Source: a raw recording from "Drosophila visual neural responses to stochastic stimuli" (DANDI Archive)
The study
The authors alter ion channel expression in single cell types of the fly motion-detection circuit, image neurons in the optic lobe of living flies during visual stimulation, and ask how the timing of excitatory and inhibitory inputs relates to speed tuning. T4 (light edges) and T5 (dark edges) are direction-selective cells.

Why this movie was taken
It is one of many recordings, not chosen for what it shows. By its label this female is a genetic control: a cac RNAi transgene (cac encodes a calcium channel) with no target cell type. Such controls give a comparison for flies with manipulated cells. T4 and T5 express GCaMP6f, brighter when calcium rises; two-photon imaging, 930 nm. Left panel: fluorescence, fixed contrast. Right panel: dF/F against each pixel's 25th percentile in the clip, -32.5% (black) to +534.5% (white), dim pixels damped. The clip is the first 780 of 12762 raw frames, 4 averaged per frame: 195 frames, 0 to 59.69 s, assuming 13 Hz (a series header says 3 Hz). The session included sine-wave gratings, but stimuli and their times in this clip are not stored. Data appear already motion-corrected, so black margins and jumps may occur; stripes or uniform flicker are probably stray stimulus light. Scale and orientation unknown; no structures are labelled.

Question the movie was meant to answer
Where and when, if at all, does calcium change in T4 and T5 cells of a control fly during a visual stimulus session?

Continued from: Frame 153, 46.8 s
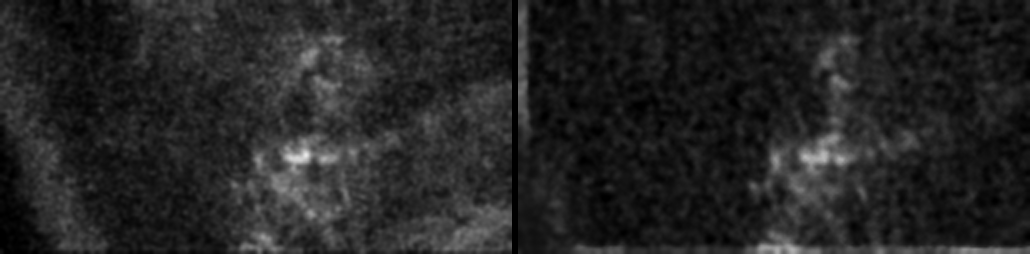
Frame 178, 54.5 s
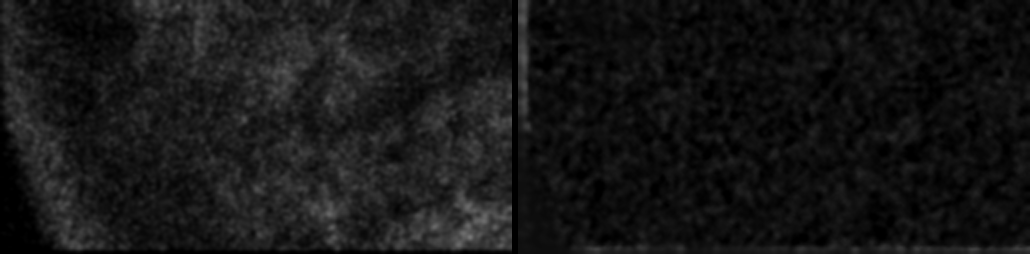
The T4/T5 wave completes its run toward the curved band, then a few processes near the clumps respond for longer before the tissue falls silent. At 47.1 s foci nearer the band fire together with a bright, elongated process on the opposite side; at 47.4 s a compact group beyond them, and at 47.7 s a small focus beside the band lead. By 48.0 s only diffuse, weak signal remains, almost gone by 49.2 s. The crossing takes about two and a half seconds, as in the earlier waves.

The band shows no rise. Stray background light falls around this wave, as it did around the 23-26 s wave, whereas it rose around the two waves that did excite the band. Band activity thus follows the probable light edges in either direction, which would fit T4 dendrites there and T5 driven by dark edges, rather than counting against paired maps. The identities remain a guess.

Near the clumps, hooked processes rise from 48.6-48.9 s, are strongest at about 49.5-50.5 s, and reach baseline by 53.2 s. They largely match those active at 21-25 s, which led a wave leaving the band and now follow one arriving there, as expected if these cells view visual space beyond the band's end of the map. At 54.5 s T4 and T5 appear at rest, probably without effective motion input.

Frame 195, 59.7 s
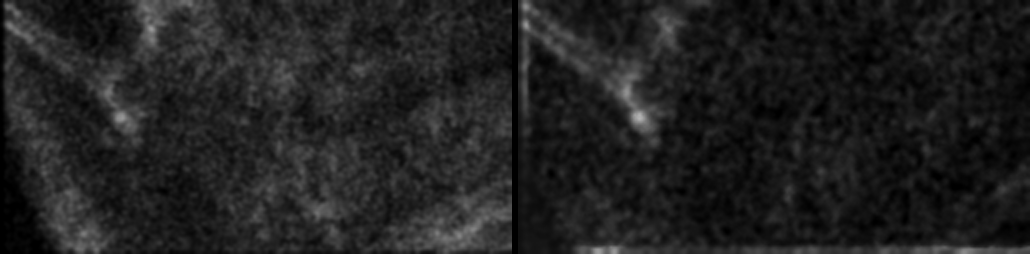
T4 and T5 processes respond again after about four seconds at rest, and the sequence closely repeats the one at 9-11 s. By 57.8 s, calcium has risen weakly in the same layer on the clumps' side of the field. The active site then drifts toward the curved band, through compact clusters farther in by 58.8 s, and is nearly silent by 59.4 s. At 59.7 s a bulb-like focus between the central neuropil and the band lights up, with two fine parallel neurites leading to it from the band's upper corner, as at 11.1 s.

Both steps come about 48.6 s after their counterparts, and the background light outside the tissue rises again as it did then. A fixed delay favours a cycling visual stimulus over spontaneous activity. The focus is therefore probably not the next stop of a front moving toward the band but the start of another outward wave; the clip ends before this can be seen.

The neurites, faint at 58.8 s and bright by 59.7 s, are probably axons with a terminal or branch point; their return at the same stage makes a chance focus change less likely. The band's opposite end brightens slightly from 58.8 s, but the frame-shift rim partly obscures it, so this is weak evidence for paired activity.

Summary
T4 and T5 cells compare the timing of excitatory and inhibitory inputs from neighbouring visual points. From other work, their axons preserve the visual map and sort by preferred direction into four lobula plate layers (PMC5582866). When the cells depolarise, calcium enters and GCaMP6f brightens.

Here the cells rested until about 8.6 s, and then one narrow layer responded (9.2–10.5 s). Four waves followed, each crossing the field in about 2.2–2.7 s: away from the curved band at 11.1–13.8 s and 23.4–25.8 s, and toward it at 33.2–35.4 s and 45.2–47.7 s. The two outward waves used one arc of processes and the two inward waves an arc beside it. The band was strongly active, in matching order, only in the first and third. Slower responses at the field's edge and near the clumps outlasted or preceded the waves (13.5–20 s, 20.9–25.5 s, 32–37 s, 48.6–52 s). After quiet from about 53 to 57.5 s, the response of 57.8–59.7 s repeated that of 9.2–11.1 s, 48.6 s later. Most groups in the waves were active for about a second, so they were probably driven by brief passage of moving edges.

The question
The movie answers this largely. Calcium clearly rises in the labelled T4/T5 processes, locally and in brief episodes: 9.2–20 s, 20.9–27 s, 32–37 s, 45.2–52 s and 57.8–59.7 s, with about seven seconds of rest at 38–45 s. The frames at 12.3, 35.1 and 59.7 s show strong, localised responses; 0.0 and 30.8 s show near-rest, apart from a weak patch at 30.8 s. Stimulus times are not stored, but stray background light rises around the first and third waves and falls around the second and fourth, so light and dark edges sweeping in two opposite directions are a good guess. Other control flies show the same background time course, and those with clear responses show waves at similar times and in the same order. Direction in visual space and speed in degrees stay unknown, T4, T5 and their layers are not labelled, and one control fly says nothing about the effect of a manipulation.

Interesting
1. The band fired with the waves at 11.7–12.3 s and, in reverse order, at 34.2–35.4 s, but not with those at 23.4–25.8 or 45.2–47.7 s. If the first pair are light edges and the second dark, the band may hold T4 dendrites, which answer only light edges, while the lobula plate receives both T4 and T5. I am sure of the pairing, moderately sure of the edge polarity, less of the identity. Labelling T4 alone, with known edges, would test it.

2. Opposite waves ran along neighbouring arcs, while waves in the same direction shared one. This is what adjacent lobula plate layers with opposite preferred directions would give. The spatial offset is clear, the layer identity a guess. Gratings in four directions, with layer markers, would test it.

3. Some processes near the clumps stayed active for about three seconds or more, and the hooked ones led an outward wave but followed an inward one. They may view space beyond the band's end of the map, or receive repeated drive. The timing is clear, its cause a guess. Mapping their receptive fields, with volumetric imaging to exclude focus changes, would test it.

